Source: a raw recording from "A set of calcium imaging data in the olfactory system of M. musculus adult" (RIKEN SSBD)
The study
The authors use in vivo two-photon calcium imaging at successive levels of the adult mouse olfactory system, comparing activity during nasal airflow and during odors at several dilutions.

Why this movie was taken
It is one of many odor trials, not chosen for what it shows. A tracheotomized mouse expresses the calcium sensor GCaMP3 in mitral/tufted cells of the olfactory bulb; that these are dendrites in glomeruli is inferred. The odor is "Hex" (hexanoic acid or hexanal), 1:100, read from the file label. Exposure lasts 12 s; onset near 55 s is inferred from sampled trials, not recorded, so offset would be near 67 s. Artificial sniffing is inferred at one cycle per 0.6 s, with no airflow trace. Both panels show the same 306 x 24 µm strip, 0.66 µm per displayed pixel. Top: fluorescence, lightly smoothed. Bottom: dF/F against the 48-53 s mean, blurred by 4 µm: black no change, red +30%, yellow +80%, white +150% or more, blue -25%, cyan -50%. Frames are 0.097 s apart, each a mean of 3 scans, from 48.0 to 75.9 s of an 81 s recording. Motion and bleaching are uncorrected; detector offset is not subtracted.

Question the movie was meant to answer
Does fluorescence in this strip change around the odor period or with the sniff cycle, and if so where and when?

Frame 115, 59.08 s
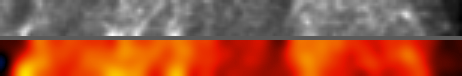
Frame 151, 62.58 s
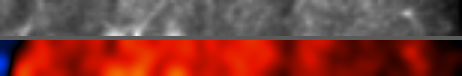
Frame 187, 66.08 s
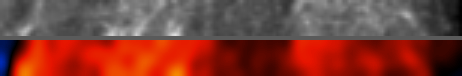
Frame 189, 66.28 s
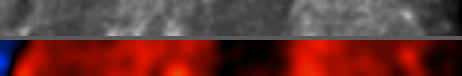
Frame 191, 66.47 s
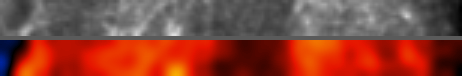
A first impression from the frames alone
Brief excitation, then suppression below the pre-odor mean with loss of the airflow rhythm, beside active dendrites. Seen: these dendrites carry the largest airflow rhythm before odor (about 8% either way) and are excited to 35-40% early in odor. They then sink 5-10% below their mean, more than 20% at the edge, with the rhythm near 2%, while the second territory a few tens of micrometers away still swings 20-30 points per sniff. Mean and rhythm return within about 2 s of offset. By the notes, the sequence occurs in four trials. Inference: delayed interglomerular inhibition by short-axon or periglomerular cells fits the order and the quick release. Sensory axons driven into block or saturation by odor could also remove the rhythm. The structure is cut by the edge of the field, so focus or lateral displacement during odor needs excluding.

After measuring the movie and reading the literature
Odor erases one glomerulus's sniff rhythm, then dims it
In four of four trials in one mouse, a bright patch of the olfactory bulb that pulses with every artificial sniff of clean air lost at least four-fifths of that pulsing as soon as one odor arrived, while it looked brighter. It then dimmed below its starting level while its neighbors kept pulsing, and it pulsed again about a second after the odor ended.

First, what could not be tested. There is no blank, second odor, dilution or mouse; no sensory-axon signal, reference dye or airflow trace; and the structure is cut by the field edge. Mechanism and generality are therefore open. One test came out against the neat story: neighbor light may account for the early brightening.

The strip's left end holds a bright structure, taken to be M/T dendrites in a glomerulus. Before odor it pulses with every artificial sniff by 12.8%, the strongest rhythm measured in the strip. At odor onset the pulsing falls to 0.6-2.1% in 4 of 4 trials, against a smallest pre-odor window of 10.7-11.7%. In this movie the neighboring territories then swing by 21% and 29%. The raw mean is still 32-43% up. It crosses baseline 3-4 s after onset and ends 17-27% below it, 4 of 4. Rhythm returns to 10.3-12.6% in the first cycles after odor, before the mean recovers.

So the first reader's observation holds, with corrections: the rhythm is larger, the dip deeper, and rhythm is lost first, not with the dip. That order is firm only for raw fluorescence. The gap brightens almost as much as the structure, and a generous correction for neighbor light removes the excitation, making loss and suppression simultaneous. The same correction leaves at most about half the rhythm. In trial 16 the upper rows keep a 4-5% rhythm reversed against the neighbor, so 'abolished' may locally mean slightly inverted.

Sideways motion is too small and would spare the rhythm. Frame averaging passes the rhythm before and after odor. Axial motion cannot be excluded outright.

Why? Simple delayed inhibition scaled to the neighbor is weakened: loss is immediate, and the dip deepens while the neighbor declines, 4 of 4. Tonic, then adapted sensory drive fits, and published suppression of M/T calcium nearly always comes with reduced glutamate (PMC8059884). Yet quick release and a possible reversed rhythm favor inhibition in the bulb, and M/T suppression survives GABA-B block (PMC8578712). I put them at 42% and 38%: effectively undecided.

Nearest opened paper: PMC8059884, which has suppressive, biphasic and non-respiratory responses. Left as new is the combination in one glomerulus, a strong clean-air rhythm lost at onset and regained at offset. The likely source, Iwata et al. 2017, was not readable and may plot it. A new case of a known kind; sensory-axon calcium with the whole structure in view would decide.

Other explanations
1. Inhibition inside the bulb (periglomerular, short-axon or feedforward), about 38%, raised after a check. For: fast release; strongly active neighbor; possible inverted residual rhythm in trials 16 and 18; possible absence of own excitation; suppressed M/T glomeruli persist under GABA-B block and vanish under APV+NBQX (PMC8578712). Against: the dip deepens while T2 declines (this movie: T2 -0.039/s, edge -0.019/s; same signs in 4 of 4), so it does not scale simply with neighbor activity; the rhythm loss is immediate, not delayed.
2. Direct receptor inhibition by the odor, about 10%. For: inhibitory responses occur in sensory glomeruli (PMC7335155). Against: early excitation, unless that is bleed light.
3. Motion or focus, about 4%. Against: strip-wide sideways shift after 58 s is 1 px or less in all four movies; a dip of 17% needs about 4 px, and even that leaves the rhythm at 12.2%. For: gap minimum moves 2-3 px left and local fits at the right end reach 3 px at onset, both confounded by uneven brightening; pure axial motion cannot be tested without a reference dye.
4. Vessel or absorption change, about 3%. Against: speed of loss and return.
5. Indicator saturation, about 3%, for rhythm loss only. Against: rhythm stays lost below baseline.

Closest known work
Nearest: PMC8059884 (opened, passages): glutamate onto, and calcium in, M/T dendrites; adapting, suppressive and biphasic responses (biphasic 3.5% of glomerulus-odor pairs), and in awake mice tonic odor responses without respiratory coupling. Same: suppression after excitation, and loss of coupling, as response types. Differs, and what is left as new: one glomerulus whose strong clean-air rhythm disappears at odor onset and returns at offset, with cycle resolution.
PMC8578712 (opened, passages): suppressed M/T glomeruli and their pharmacology. Differs: no airflow rhythm.
PMC11908152 (opened, passages): suppressed and non-monotonic M/T glomeruli, modeled with interglomerular inhibition. Differs: concentration, not sniff rhythm.
PMC6597857 (opened, passages): inhalation-linked suppression of M/T cells, including by clean air.
PMC13116878 (opened, passages): stable basal glomerular map partly driven by airflow, allowing graded decreases. Differs: not sniff-resolved.
PMC7378796 (opened, passages): sniff-locking in sensory axons and M/T cells.
PMC7335155 (opened, passages): antagonism and inhibition in sensory neurons.
PMC3610170 (opened, passages): M/T imaging in anesthetized and awake mice; nothing matching in the passages read.
PMC6474342, Economo et al. 2016: tried, not open.

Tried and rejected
Sideways shift: registration with injected-shift control, plus simulated shifts; too small, and does not remove rhythm. Clipping: 0% of edge pixels in every window of the movies whose output was shown (output cut off before trial 17). Bleaching: rhythm returns. Averaging: each frame is 3 scans at about 0.097 s, some 6 frames per 0.6 s cycle, which passes the rhythm before and after odor, so averaging cannot remove it only in between. Smoothing blurs gap and edge together and can add neighbor light. The excerpt (48-75.9 s) cuts off late recovery. A single optical plane with out-of-focus light could produce the early brightening but not the dip.
Detrending: cubic instead of quadratic gives the same loss.
Cancellation: could neighbor light cancel a surviving rhythm? Edge and T2 are nearly in phase before odor (about 9-11 deg apart in two trials), so only a reversed edge rhythm could cancel. Adding back bleed up to beta 0.6 leaves at most 4.6-6.6% against 13.3-14.1% before: loss of at least half survives the most generous correction.
Failed or weak: phase of the residual does not identify its source; bleed correction does not settle whether the edge itself is excited.
In passing, 4 of 4: T1 (x 295-330) falls from 5.8-7.1% to 0.7-1.6% rhythm after odor with a mean of -15 to -20%, so rhythm loss with a sunken mean is not unique to the edge.

